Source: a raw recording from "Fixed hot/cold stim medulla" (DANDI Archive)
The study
The authors image live larval zebrafish by two-photon microscopy while the water flowing past them is warmed and cooled, to ask how neurons of the medulla represent hot and cold.

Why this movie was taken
It is one of many recordings; optical planes were recorded one after another, each during its own run of the same roughly 18 min sequence. This is plane index 0 of fish 94 (5 days post fertilisation, nac -/-; Elavl3-H2B:GCaMP6s), aimed at the medulla; neighbouring regions may be included. GCaMP6s is in neuronal nuclei: each small spot is a nucleus, brighter when its neuron is active. One grey panel, 0-1068 s, 171 frames, each a 6.3 s average of 15 raw frames, so faster changes are lost; 0.893 µm per pixel, lightly smoothed, fixed contrast. Motion and bleaching are uncorrected; focus may drift, fine speckle is photon noise, and the picture may be rotated or mirrored. Approximate temperature: 24.7 °C at start; cooling to 19.2 (35-81 s); stepwise warming to 33.5 (81-226 s, with brief coolings); slow drift to 31.9 (to 320 s); cooling to 18.6 (320-420 s); hold; warming to 24.8 (498-546 s) and 31.8 (629-665 s); cooling to 26.0 (739-810 s) and 18.9 (872-925 s); warming to 28.3 (974-1013 s); dip to 25.4 (1026-1053 s); rewarming to 28.3 by 1068 s. The recording was not selected for its content and may be uneventful.

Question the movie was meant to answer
Does nuclear fluorescence in this plane change with water temperature, and if so, in which cells, where, and at which phases of the sequence?

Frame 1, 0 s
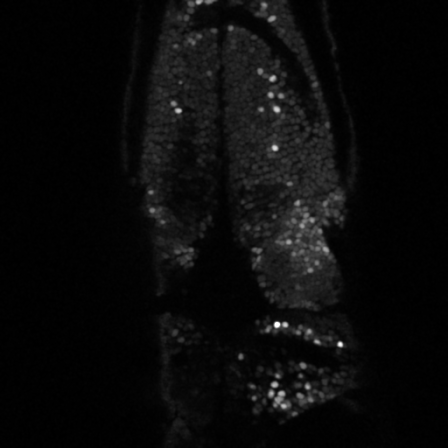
The system is the brain of a 5-day-old zebrafish turning water temperature into neural activity. In other larval zebrafish work, trigeminal and other somatosensory neurons detect skin temperature and excite hindbrain circuits, where some cells follow the temperature itself and others its rate of change. Those circuits guide swimming away from harmful heat or cold, which matters because the water largely sets the larva's body temperature. The coming ramps and holds could separate warm from cold responses and transient from sustained ones. Spiking lets calcium in, and nuclear GCaMP6s reports it with seconds of lag, so brief bursts are blurred.

At 24.7 °C, before the first cooling, most neurons in the densely packed lobes flanking the midline are dim, apart from a short chain of bright nuclei beside the curved gap and a few isolated ones. Brighter neurons also gather in a lateral patch, in a curved row and in a loose cluster beyond the wide dark gap, nearly all on one side. The brain is probably tilted, so the two sides are cut at different depths, and this asymmetry need not be functional. Deeper planes of this fish show a hindbrain that narrows away from the dark gap, so the lobes are probably dorsal medulla, the gap the fourth ventricle, and the row and cluster beyond it cerebellum, though no marker confirms this. A single frame cannot distinguish ongoing firing from strong indicator expression, so this is a baseline, not yet a thermal response.

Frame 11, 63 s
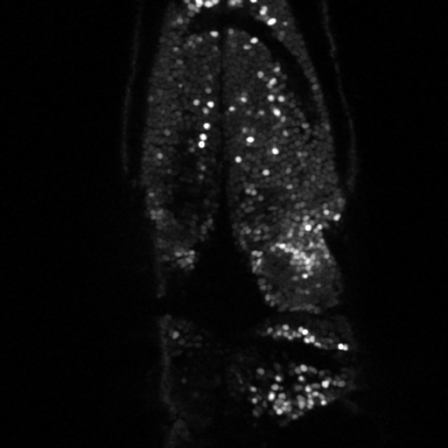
Cooling appears to recruit a sparse set of brain neurons early. They are quiet at 31 s, begin to brighten at 38 s, only seconds into the ramp and with the water less than about 1 °C down, and by 44 s neurons flanking the midline on both sides are strongly on. Several stay bright to 63 s. Most neighbours remain dim, which argues against a general temperature effect on GCaMP6s or a focus shift. Other neurons, toward the end of the lobes beside the curved gap, peak by 44 s and then fade although cooling continues, as expected if they signal cooling onset. The lateral patch builds more slowly, with a band of its neurons brightest at 63 s, perhaps through downstream integration or sensitivity to absolute cold.

Some of this could be motor. Nuclei smear at 38 s, the very frame in which the midline neurons first brighten, so a movement accompanied the onset, although the following sharp frames show their firing outlasting it. A few lateral neurons also flared at 13 s, before any cooling, while the midline neurons stayed silent. One ramp cannot yet separate cold from cooling rate or arousal.

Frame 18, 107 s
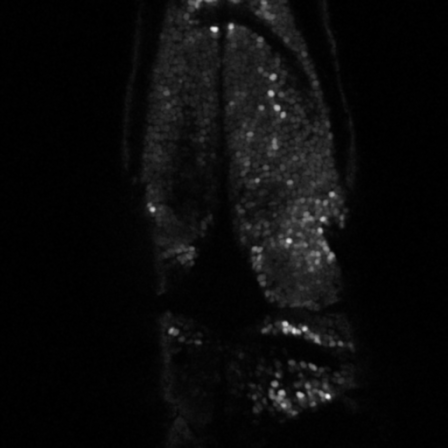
The cooling-recruited neurons shut down once the water starts to warm, while a smaller set turns on. Through 75 s the midline neurons hold their activity, more join them in a column on one side by 88 s, and the lateral band keeps brightening. After warming starts at 81 s, the band is already dimmer at 88 s, whereas most midline neurons fade through 94 and 101 s and are nearly silent by 107 s. The water is probably still colder than at the start, so absolute cold alone explains this poorly. Cooling rate, or recent cooling integrated over seconds, fits better, with slow calcium clearance stretching the decay. This weakens my earlier suggestion that the lateral band tracks absolute cold.

A few neurons at the lateral edges of both sides brighten at 94 s, making them candidate warming-onset cells. A short chain beside the curved gap stays active across the reversal, so it need not share the midline cells' tuning. Smearing at 107 s suggests movement, but the shutdown came earlier.

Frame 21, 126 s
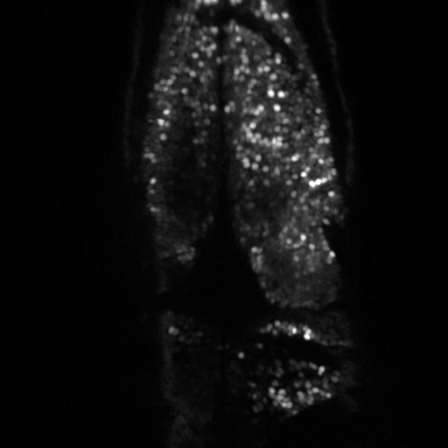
Neurons become active in two ways just as the water stops warming: a small group builds steadily, and broader groups fire in bursts. The water levels off near 24.7 °C at about 109 s and then eases down slightly, so warming itself cannot be the direct drive. The short chain beside the curved gap, together with neighbours that were dim, strengthens from 107 to 119 s and stays bright at 126 s, as expected of a persistent state or a delayed response to the warming just past. A cluster beside the midline and neurons toward that end of the lobe flare at 113 s. Many have dimmed by 119 s, though a few midline cells that cooling had recruited stay on, perhaps answering the small reversal.

At 126 s a much larger population switches on across both lobes, including a tight lateral row that was quiet at 119 s. Many neighbours stay dim and the cluster beyond the dark gap changes little, so these neurons are probably firing, rather than all nuclei brightening through temperature or focus. The water is close to its starting temperature and barely changing, which argues against a heat threshold or a warming step. Nuclei smear at 107-113 s and again at 126 s, so a swim bout is the likelier trigger, though the slight cooling could contribute.

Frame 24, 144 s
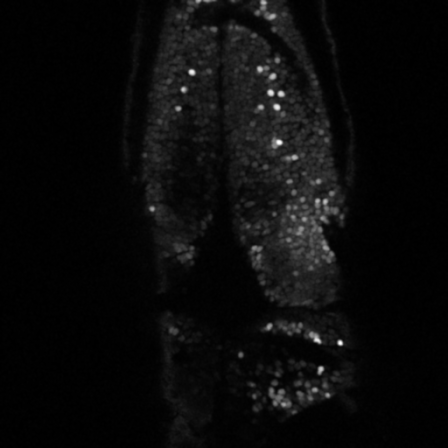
The broad burst was transient, and its end exposes a sparse set of neurons that keep firing. Activity still fills both lobes at 132 s, with some new members, then falls through 138 s until most cells, including the tight lateral row, are nearly dark at 144 s. The water changes little over this time, easing to about 23.8 °C by 138 s before warming resumes, so temperature accounts poorly for either the start or the end of the burst. Smearing of nuclei at 126 s makes a swim or arousal event the likelier cause.

The chain beside the curved gap stays bright while its neighbours decay within about 12 s, so slow calcium clearance alone is unlikely to explain it. Comparable neurons in the opposite lobe brighten by 132 s and two remain strong, suggesting a bilateral population, perhaps in a lasting behavioural state. A more central neuron also brightens at 132 s and persists. At the lateral end of the curved row, one neuron turns on at 138 s, after the burst, so it follows different timing.

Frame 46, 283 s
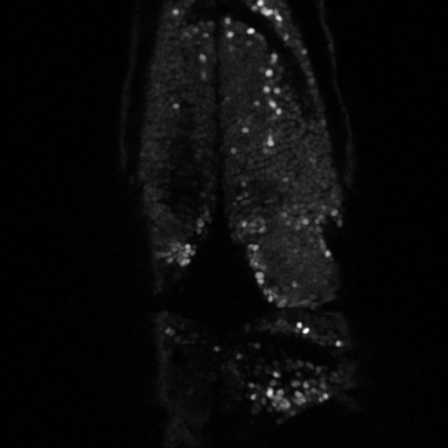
Activity narrows to a sustained core as warming gives way to the hot plateau. The chain beside the curved gap is still bright at 283 s, almost a minute after warming ended at about 226 s, so these neurons cannot be signalling warming rate alone. Sustained warmth or a lasting arousal state fits better, although the chain's earlier activity in the cold argues against a simple heat threshold. Most comparable neurons in the opposite lobe fade by 170-188 s, which weakens my suggestion of a matched bilateral population.

The midline columns ignore a brief cooling from about 30 to 28.5 °C at 178-197 s, so a fall in temperature within the warm range is not enough to recruit them. Some midline cells in one lobe flare at 214 s, when nuclei blur, and mostly fade by 239 s, more like movement than thermal drive. The lateral patch largely shuts down by 170 s, apart from a brief flare of scattered cells near 220-239 s.

Neurons along the medial rim of one lobe brighten during that brief cooling, drop as warming resumes, and brighten again by 239 s with a cluster on the opposite side, once the water begins its slow fall from 33.5 °C. Falling temperature fits them better than heat, though slow tissue shifts could contribute. The coming cooling should test these groups.

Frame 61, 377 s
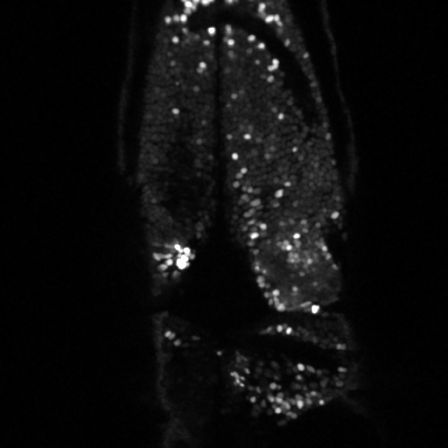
Cooling reverses the activity balance: neurons sustained on the hot plateau fade while cold-recruited groups switch on at different points in the ramp. The chain beside the curved gap holds through 327 s, dims by 346 s and is mostly silent at 377 s, although a few cells at its end stay bright or strengthen. The same chain stayed bright through the first cooling down to about 19 °C, so cooling does not silence it reliably. Its loss now fits the end of prolonged warmth or of a lasting state equally well.

Neurons beyond the curved gap and the medial cluster opposite strengthen by 346 s, and the cluster intensifies through 377 s to several times its level on the plateau. This fits a response to cooling out of heat. The lateral patch follows by 364 s, while the water is probably still above its starting temperature, so it needs no absolute cold.

The midline column appears only by about 377 s, near 24 °C, although its first response came within about 10 s of cooling onset. Cooling rate alone fits poorly; these cells may need both falling temperature and a cool range. Some nuclei shift by 364 s, so focus drift may exaggerate individual gains or losses.

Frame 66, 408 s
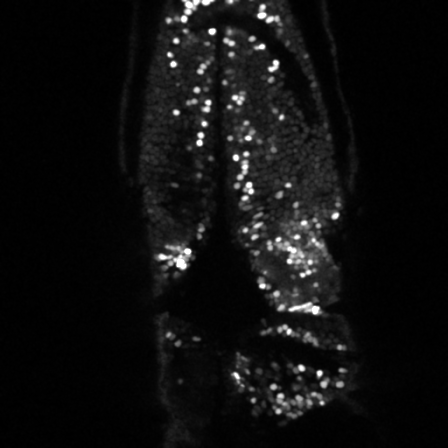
Deeper cooling now recruits the midline columns on both sides, one cell after another. A few neurons in one lobe lead by 383 s, the opposite column follows from about 390 s, and by 402 s both are strong and level off through 408 s. The water is probably near 23.5 °C when they start, close to where they appeared in the first ramp, although this ramp had already run for about a minute, not under 10 s. A cool threshold therefore explains the onset better than time since cooling began. Their early shutdown during warming still suggests that falling temperature is also needed, so the coming cold hold is a direct test.

The lateral patch keeps enlarging as dim neurons join, and the curved row gains active cells, consistent with graded recruitment. The opposite medial cluster stops growing and slightly dims, so it probably signals an earlier phase of cooling. Most neighbouring nuclei stay dim and in place, so focus drift cannot easily explain the paired columns.

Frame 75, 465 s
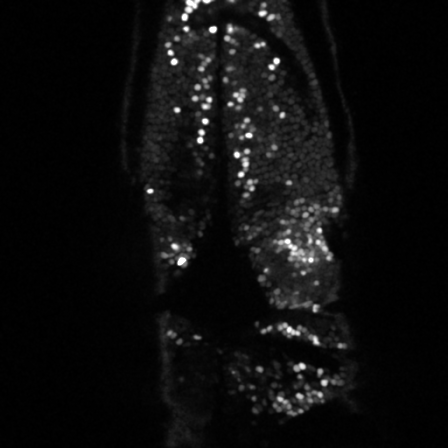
The cold hold separates neurons that keep signalling cold from those that adapt once cooling stops. Both midline columns are still active at 465 s, about 45 s after the water levelled off near 18.6 °C. This is too long for calcium clearance alone, so my suggestion that they also need falling temperature looks wrong. Steady cold probably sustains them, and rising temperature may have actively silenced them after the first ramp.

The opposite medial cluster behaves differently, dimming progressively from about 434 s until only a few strong cells remain. Neurons on the medial side of the lateral patch peak near 427-440 s and then fade, as expected if they carry cooling rate or adapt to cold. The patch itself stays active while its membership shifts toward the lateral edge, and the curved row persists. The bright strip at the lobe's end follows the same course, falling steadily from about 440 s to less than a third by 465 s. The tissue hardly moves over this time, so this also looks like a cooling signal ending rather than a focus loss. One neuron at the opposite lateral margin appears at 459 s and stays bright, without a matching temperature step.

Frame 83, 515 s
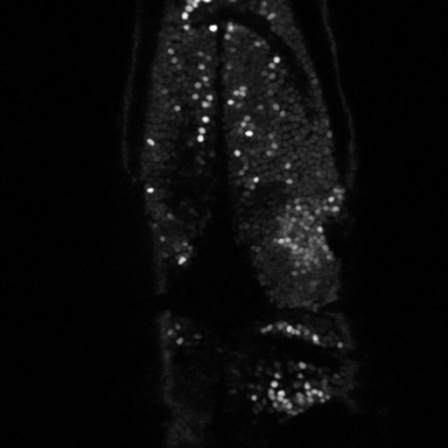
Prolonged cold leaves only a core of the midline columns signalling, and the start of warming then brings a second change. Many column neurons, especially in the lobe with the lateral patch, fade from about 484 s while the water is still held near 18.6 °C, so they probably adapt. My earlier claim that steady cold sustains both columns therefore holds only for a subset. That subset remains bright at 515 s, about 17 s into warming, though slow calcium clearance could contribute.

The lateral patch stays strong through 496 s, then its brightest neurons drop by 515 s, near 21 °C, again losing activity when cold reverses. Two neurons at the opposite lateral margin light up at 515 s, and cells at the patch's outer edge strengthen from 509 s. This timing resembles the first warming and supports warming-onset cells, although one margin neuron also fired at 459-478 s without warming. The tissue shifts slightly by 515 s, so focus may exaggerate some losses.

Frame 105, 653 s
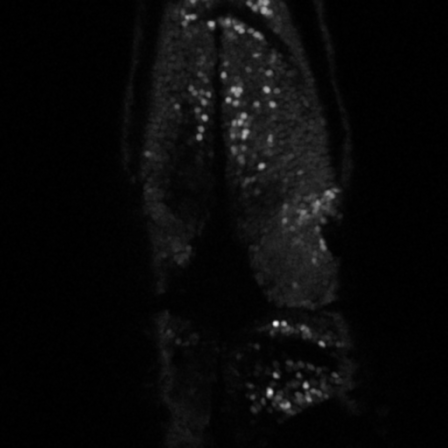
Warming silences the cold-responsive midline neurons, but stopping at 24.8 °C brings a subset back. Both columns are nearly dark at 540 s, then a few cells in the lobe with the lateral patch recover by 584 s and stay on through 628 s in steady water, while the opposite column only flickers, most strongly at 616-622 s. They were silent at almost this temperature at the start, so cold alone cannot explain their firing; recent thermal history, rebound from inhibition or arousal could. When warming resumes at 629 s the activity drops again, the opposite column first, and both are weak by 647 s. The flare of both columns at 653 s comes in a frame where nuclei smear, so it is more likely tied to movement than to warming.

A tight lateral row and nearby neurons flare at 540 s, near 24 °C, and largely fade by 559 s. Probably the same row fired near this temperature at 126 s, when the water was easing down rather than warming, so a pure warming signal fits poorly; passage near 24 °C or arousal remains possible.

The lateral patch fades toward an outer band, consistent with cold preference. Much of the chain beside the curved gap recovers by 565-578 s in steady 24.8 °C water and dims somewhat from 641 s, so renewed warming does not strengthen it.

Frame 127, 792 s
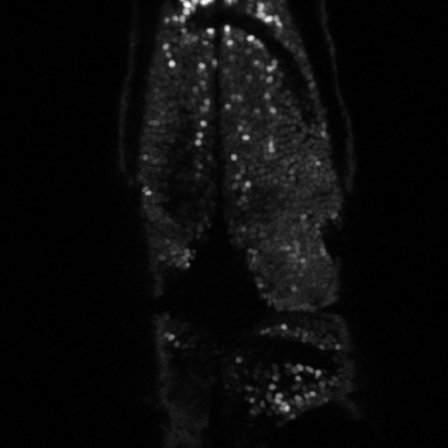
Warmth silences most midline column neurons, and sustained cooling then recruits them while the water is still warm. Both columns are largely dark by 678 s, just after warming stops near 31.8 °C. On the warm hold the opposite column flashes at 722-729 s and fades again by 735 s, and cells in the lobe with the lateral patch flicker throughout. The scattered midline activity at 766 s is therefore not yet a clear cooling response. From about 785 s, near 28 °C, the opposite column turns on and stays on, with more cells joining toward 792 s. These are the same cells as before, so my cool threshold near 23.5 °C is wrong; prolonged falling relative to recent warmth fits better. Neurons beyond the curved gap strengthen too, and the opposite medial cluster only slightly.

A scatter of cells in the upper and outer lateral patch fires at 666-697 s on the warm hold, perhaps through state or movement. The patch's main body stays near its minimum, about a quarter of its level in deep cold, so most of it still prefers cold. The outer cells fade through 748 s, when different nuclei come into view, so a focus shift probably contributes. The chain beside the curved gap persists through the hold, weaker by the end of it, and is dimmer still at 792 s.

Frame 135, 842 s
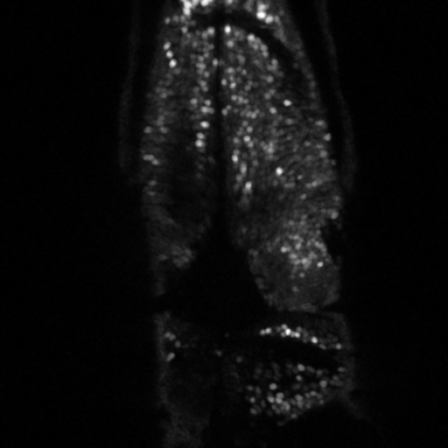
Two brain-wide bursts now ride on top of slower, cooling-linked activity. At 810 s, as the fast cooling ends near 26 °C, neurons across both lobes switch on, and most fade by 823 s. A second burst begins at 842 s while the water only drifts down by about 1 °C over 40 s, so it needs no temperature step. Nuclei smear in both bursts, so swimming or arousal probably drives them, although motion blur exaggerates how many cells seem to join.

Between bursts, the midline columns stay active at 836 s, about 26 s after the fast cooling ended and near 25.4 °C. They were silent at 24.7 °C at the start, so temperature alone cannot sustain them here. The remaining slow fall, a persistent state or comparison with the recent warmth could. The opposite medial cluster instead fades as the cooling slows, again consistent with a cooling-rate signal.

The lateral patch and curved row keep growing during the slow drift, perhaps as slow integrators or through arousal. One neuron midway across a lobe turns on at 823 s and persists, without an obvious thermal cue.

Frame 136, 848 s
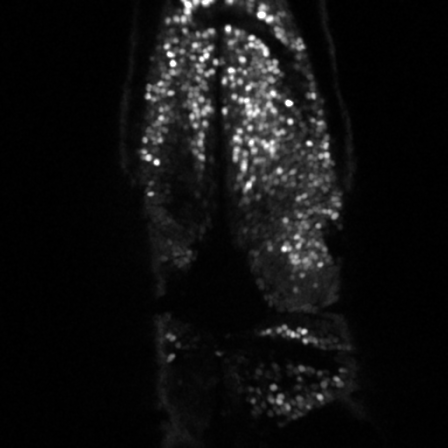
The second burst grows into a much larger recruitment of neurons across both lobes, although the water is only drifting slowly near 25 °C. Many cells beside the midline, through the middle of one lobe and along the lateral margins brighten together. Most nuclei are now sharper, so motion blur cannot account for this spread, as I suggested at 842 s. The smearing came first, which fits a swim or arousal event whose spiking nuclear GCaMP6s is still reporting seconds later, though no behaviour is recorded here.

The recruitment is selective. The cells that brighten beside the midline are mostly not the cooling-responsive ones: individual column neurons active at 836 s hold or dim, in both lobes, while most other lobe neurons brighten. The columns and the burst therefore probably carry largely separate drives, and the burst state may even suppress the cooling response, although a focus shift after movement could dim some of these nuclei. Neurons beyond the curved gap brighten as well, whereas the loose cluster beyond the wide dark gap changes little, so a uniform gain in brightness fits poorly. The lateral patch gains too, mostly toward the rest of its lobe.

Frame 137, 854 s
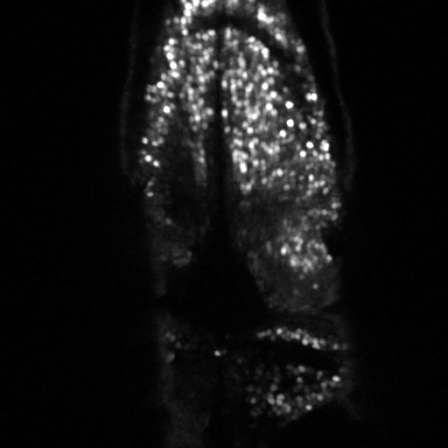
The second burst spreads further rather than collapsing, with activity across both lobes about 12 s after it began, by which time most of the 810 s burst had faded. With the water only drifting slowly near 25 °C and the next cooling not due until 872 s, repeated swimming or sustained arousal is the likelier drive, and slow nuclear calcium clearance would extend it.

The active set is also changing. Several well-separated neurons between the medial field and the lateral margin brighten in the lobe with the lateral patch, as does a chain along the opposite lobe's outer edge. Some could be late-recruited cells. However, many medial nuclei are now stretched or merged, the far end of the opposite midline column turns diffuse, and nuclei beyond the dark gap fade while one near the midline appears. The brain has probably moved and shifted focus, so individual gains and losses here are weak evidence of firing.

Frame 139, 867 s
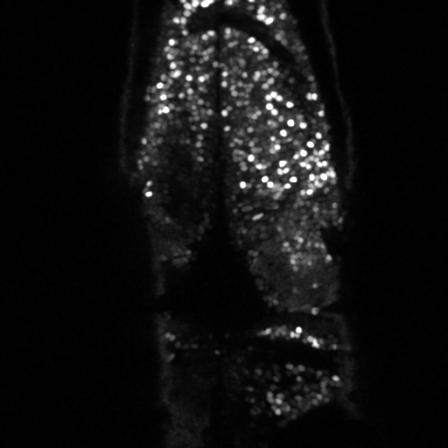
The broad burst is now ending, leaving a different, sparser set of neurons active before the next cooling at 872 s. Many medial neurons in both lobes dim through 861 s and are weak by 867 s, including much of the midline columns, as expected when spiking stops and nuclear calcium clears over seconds. Meanwhile, separated neurons between the medial field and the lateral margin, in the lobe with the lateral patch, stay bright, and more join toward the patch. Several were already bright at 854 s and hold their positions, so my doubt about those gains was too broad; sustained firing is likely. The water is only drifting, near 24.6 °C, so a lasting post-movement or arousal state could drive them.

The lateral patch fades too, and a pair at the opposite margin brightens by 861 s. However, an elongated nucleus and previously unseen dim nuclei emerge near the patch, so a focus shift probably contributes to local gains and losses. The cluster beyond the dark gap changes little, arguing against general bleaching.

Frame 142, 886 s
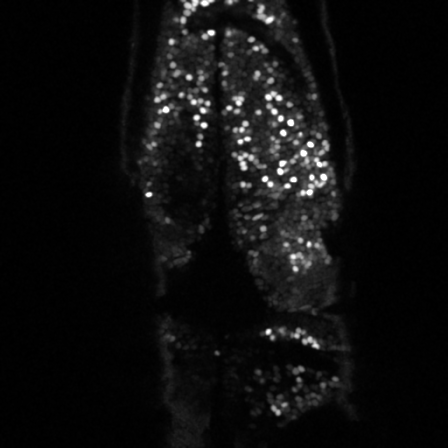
The midline columns return as the brain-wide burst dies away and a new cooling ramp begins. One column cell is already recovering at 867 s, several in both lobes are bright by 873 s, when cooling has barely started, and by 880 s a chain beside the midline in one lobe and several small groups in the other are strong. They hold through 886 s, near 23 °C. Much of this could be recovery of cells that were active before the burst, with cooling adding to it. The water is at about 24.5 to 23.5 °C when they return, close to where the first two coolings recruited them, so this onset cannot separate falling temperature from a cool threshold. Medial neighbours fade at the same time and nuclei stay sharp, so these gains fit neither another movement burst nor general brightening.

A few neurons in the lateral patch also strengthen from 880 s, perhaps renewed cooling input. The separated mid-lobe neurons mostly persist through the onset, as expected of a lasting state rather than cooling. One of the opposite margin pair fades while its partner stays bright, so they need not share a drive.

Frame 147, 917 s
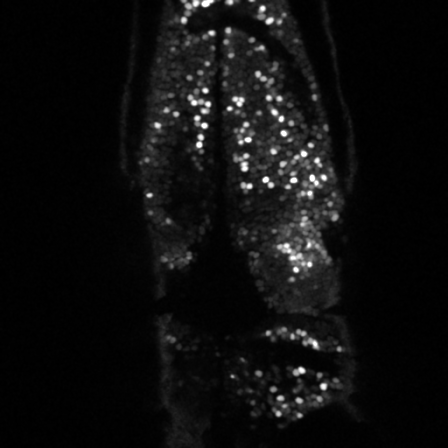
Deepening cold now sustains the midline columns while much of the other activity falls away. Column neurons in both lobes stay bright through 917 s, when the water is probably near 20 °C. Those at the end nearer the wide dark gap strengthen, including a pair in the lobe with the lateral patch. This resembles the cell-by-cell recruitment in the second cooling and probably reflects graded cold drive.

Other neurons dissociate from them. The group at the lateral margin, between the mid-lobe field and the patch, stays strong through 905 s and then dims, and several separated mid-lobe cells fade too, as expected of adaptation or waning arousal. Outer neurons in the opposite lobe also weaken, leaving its column prominent.

The lateral patch brightens steadily through the ramp, faster from 911 s, as it did in the earlier coolings, favouring slow integration or graded sensitivity to cold. However, elongated nuclei near it disappear and nuclei in the cluster beyond the dark gap change, so gradual focus drift probably contributes to local changes there.

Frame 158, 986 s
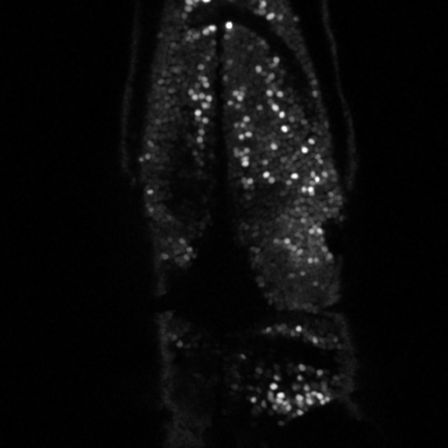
The midline columns hold a sustained response throughout the cold plateau, then weaken soon after warming begins. Most column neurons in both lobes stay bright through 974 s, about 49 s after cooling ended, so falling temperature is not needed to maintain them. This plateau ends before the roughly 60 s at which many faded in the earlier hold, so it doesn't test that slow adaptation. By 986 s, with the water probably near 22 °C, both columns are clearly dimmer, as expected from lost cold drive or active inhibition, with residual calcium still clearing.

Several separated mid-lobe neurons lose less signal, so the column decline is not simply uniform dimming. Outer neurons in the opposite lobe fade early in the hold, while one at the midline tip of the other lobe strengthens by 942 s and stays bright into warming.

The lateral patch's activity moves toward its outer edge during the cold, then drops at 986 s along with the curved row. The tissue also shifts in that frame, so focus probably exaggerates these losses and clouds the gains beyond the dark gap.

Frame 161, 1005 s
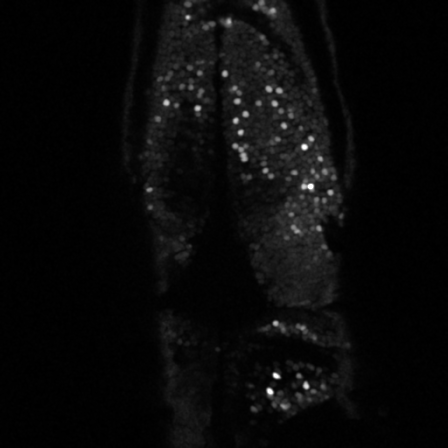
Warming now silences the midline columns unequally. The opposite column collapses by 993 s, near 23 °C, and by 999 s little remains except one strong neuron. In the lobe with the lateral patch, most strongly cold-driven cells collapse just as completely, but a core persists, and several of its cells strengthen slightly by 1005 s, near 26 °C. Some of that core was weak in the earlier colds and had brightened with the burst at 848-861 s, so a lasting state after the burst may hold it, rather than cold or falling temperature. Residual calcium could slow a decline but cannot explain a late gain. The dark zone beside the opposite column widens as its nuclei vanish, so a focus shift probably exaggerates that collapse.

Separated mid-lobe neurons fade gradually, while a few near the lateral margin stay bright, again suggesting a lasting state. One midline neuron and one outer neuron in the opposite lobe stand out only at 1005 s, making them candidate warming responders. No lobe-wide burst accompanies this ramp. The lateral patch keeps weakening, and the cluster beyond the dark gap also loses many nuclei, though drift makes both losses uncertain.

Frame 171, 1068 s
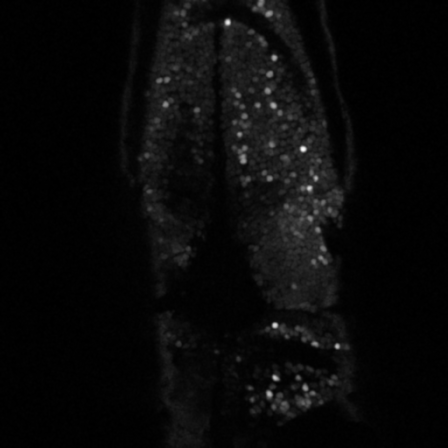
The midline columns keep winding down and are not re-recruited by the dip toward 25.4 °C. In the lobe with the lateral patch, the column fades from 1018 s and stays weak through 1055 s, with only a dim core at 1068 s. Earlier cooling recruited these cells within about 1 °C, so falling temperature alone is not sufficient. Adaptation after the long cold is possible, and focus movement could hide some cells.

The curved row does fit a cooling response: a pair brightens at 1037 s, several are strong by 1049-1055 s, and most dim by 1068 s during rewarming. The lateral patch's outer edge instead peaks at 1037 s, early in the dip, and a mid-lobe pair is already bright at 1024 s, before it starts.

The outer neurons opposite stay bright through the dip and fade on rewarming, so my warming label for one of them looks wrong; the midline candidate is gone by 1024 s. The midline-tip neuron strengthens by 1037 s and persists, perhaps as a lasting state. Tissue shifts at 1037 s and again by 1049 s make changes beyond the gap uncertain.

